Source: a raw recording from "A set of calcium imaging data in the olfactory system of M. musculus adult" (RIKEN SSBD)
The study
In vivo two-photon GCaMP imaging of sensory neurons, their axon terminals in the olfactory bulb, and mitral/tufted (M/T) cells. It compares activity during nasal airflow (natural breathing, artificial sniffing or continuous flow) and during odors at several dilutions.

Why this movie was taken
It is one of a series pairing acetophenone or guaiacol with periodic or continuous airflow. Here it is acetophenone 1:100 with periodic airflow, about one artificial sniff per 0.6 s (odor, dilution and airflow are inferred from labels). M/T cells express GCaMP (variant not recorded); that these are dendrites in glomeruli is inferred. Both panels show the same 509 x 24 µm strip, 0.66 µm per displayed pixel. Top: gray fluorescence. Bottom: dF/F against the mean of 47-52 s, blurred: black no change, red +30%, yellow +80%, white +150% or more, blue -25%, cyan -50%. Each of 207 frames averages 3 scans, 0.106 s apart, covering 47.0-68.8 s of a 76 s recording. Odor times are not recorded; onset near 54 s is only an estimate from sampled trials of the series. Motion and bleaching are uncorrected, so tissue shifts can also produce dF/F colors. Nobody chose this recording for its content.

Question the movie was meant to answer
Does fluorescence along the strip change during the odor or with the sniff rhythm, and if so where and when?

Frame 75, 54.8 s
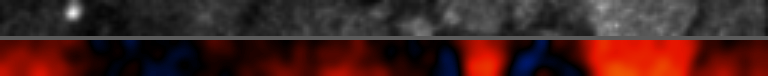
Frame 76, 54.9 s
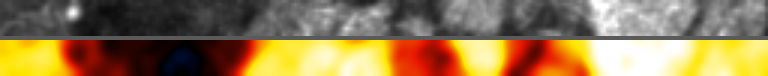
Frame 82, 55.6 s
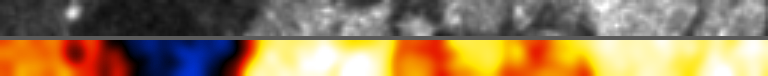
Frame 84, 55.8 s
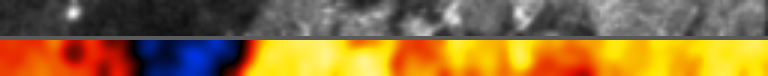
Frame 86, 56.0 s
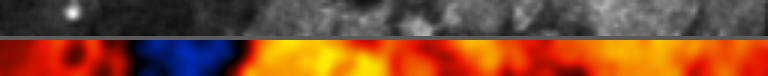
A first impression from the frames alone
The zones that respond first to odor are the ones that later lose excitation or fall below reference. At 54.8 s three separated zones lead the odor response: far-end block and narrow zone (about 33%) and outer tissue (about 17%), while mid-strip and far edge are barely changed. By 57.6-58.7 s the block, the narrow zone and the outermost tissue are below reference, while the later-joining mid-strip and far edge stay sniff-driven until about 61 s. The notes describe the block's reversal but not this link between order of onset and later fate. In established work, short latency often marks high receptor sensitivity. At a strong dilution, the most sensitive sensory neurons could adapt or enter depolarization block, or their glomeruli could recruit the most inhibition. That cause is inference, and there are only about five zones.

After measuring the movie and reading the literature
Early responders among those that fall silent
In one strip of a mouse's smell center, three patches that were among the first to respond to strong acetophenone lost their response within about two to four seconds while some later patches kept pulsing with each sniff, but it is not established that responding early is what marks a patch for silence.

The decisive tests, an acetophenone dilution series, sensory axon imaging and other fields, could not be run, and two checks went against the strong form of the claim.

A glomerulus gathers sensory axons that share one receptor, so zones along this strip probably report different receptors; zone identity is inferred. The reader proposed that the zones first to respond to strong acetophenone are those that later lose excitation.

The loss is secure. Block, narrow and outer zones lose their response and most sniff rhythm within about two to four seconds in 3 of 3 acetophenone trials. In the main movie they end near -23, -6 and -6%, while mid-strip and edge remain at +25 and +42% and two late-starting clumps grow to +58 and +111%. Only the block is clearly below reference.

The early order is weaker. At frame 75 the three zones have reached 17-23% of their own peaks, against 12% for edge and 5% for mid-strip. The gap is 20-40 ms, less than a frame. Against mid-strip it exceeds z 2 in 7 of 9 zone-trials; against the edge in 3 of 9, all in the continuous trial, so in the periodic trials airflow fluctuation could produce it. The link is also inexact: of five zones that lose excitation in the main movie, three lead, and earliness is entangled with peak size (rho 0.68-0.87). Zone-level permutation tests do not reach significance. Three-scan averaging could affect the fine order but not a loss lasting seconds.

With guaiacol 1:1000 the three zones stayed sniff-driven in 9 of 9 zone-trials, and early zones did not lose more. Collapse is therefore stimulus-specific; odor and dilution changed together, so concentration is untested.

The likeliest cause, about 0.5, is strong drive to sensitive sensory neurons that then adapt or fall silent. That is inference, backed by glutamate imaging in which the most sensitive glomerulus adapts at high concentration while others facilitate (PMC8059884). Chance or confounding is about 0.25. Inhibition is about 0.2; a recent preprint reports suppression of later rather than earlier glomeruli within a sniff.

The source paper could not be read; the record states no result. Adaptation of strongly driven glomeruli is known. What might be new is onset order predicting fate over seconds, but this one strip, with the same zones in every trial, only suggests it.

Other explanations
1. Chance or confounded pairing of latency and fate, about 0.25. For: lead over the edge is within fluctuation in 2 of 3 trials; earliness and peak correlate at 0.68-0.87; two of five losing zones do not lead; five-zone permutation p 0.07-0.34; the three trials reuse the same zones. Against: sign agrees in 18 of 18 leader-follower comparisons (not independent).

2. Inhibition recruited by strongly driven glomeruli, within or between glomeruli, about 0.2. For: slow decline below reference; the never-excited dark zone dips to -15%; the weak non-leading losers (left clump, gap) suit inhibition from neighbors. Against: clumps near suppressed zones facilitate to +58 and +111%; PMC12236928 reports suppression of outputs of later glomeruli, the opposite sense.

3. Measurement artefact as the source of the whole pattern, below 0.05. Three-scan averaging, interpolation and sniff-phase offsets could produce part of the small latency order, especially leader versus edge; they cannot produce loss lasting seconds. Blur (4 um) could mix signals at narrow zones, clumps and gap, not in the wide block. Clipping was checked on the gray panel; bleaching would not spare mid and edge.

4. Fixed zone property regardless of stimulus: excluded by guaiacol (9 of 9 zone-trials stay driven).

Adaptation and inhibition may coexist.

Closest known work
Nearest: PMC8059884 (opened). Same: within one field, strong odor makes sensitive or strongly responding glomeruli adapt while weaker ones facilitate (Fig. 5E caption), and sniff coherence falls with concentration (Fig. 4). Differs: it measures glutamate input and ties adaptation to sensitivity or strength, not onset order, in the passages read; biphasic pairs were 3.5%. Left as new: only the suggested link between onset order and fate in mitral/tufted output, not secured here.

PMC12236928 (opened passages): onset latency predicts mitral/tufted output, but later glomeruli are the suppressed ones, within a sniff.

PMC11908152 (opened passages): non-monotonic mitral/tufted glomeruli including for acetophenone, described as not rapid adaptation; latency not used in passages read.

PMC7198493 (opened passages): depolarization-linked silencing of sensory neurons lacking OMP; mechanistic support only.

Lecoq 2009 (PMC6666444): tried, not open; known only from citations on sensory-neuron adaptation.

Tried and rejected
- Earliness as a pure product of peak size or clipping: not fully rejected. Normalizing on the gray panel keeps the order, but earliness and peak correlate at 0.68-0.87 across zones.
- My earlier bin result that peak does not predict fate (rho -0.01 to -0.27): weakened, since by zone it is -0.38 to -0.47.
- Lead over the edge as a repeatable fact: not upheld in the two periodic trials.
- Fixed zone property: rejected by three guaiacol movies.
- The rule in guaiacol: absent. The edge, early there, has long first responses and an adaptation index of -0.44 to -0.50, but the block declines as much (-0.41 to -0.47) without leading, and narrow is earliest in trial 101 with only -0.20.
- Tests that could not be run: acetophenone dilution series, sensory axon imaging, other fields or animals.

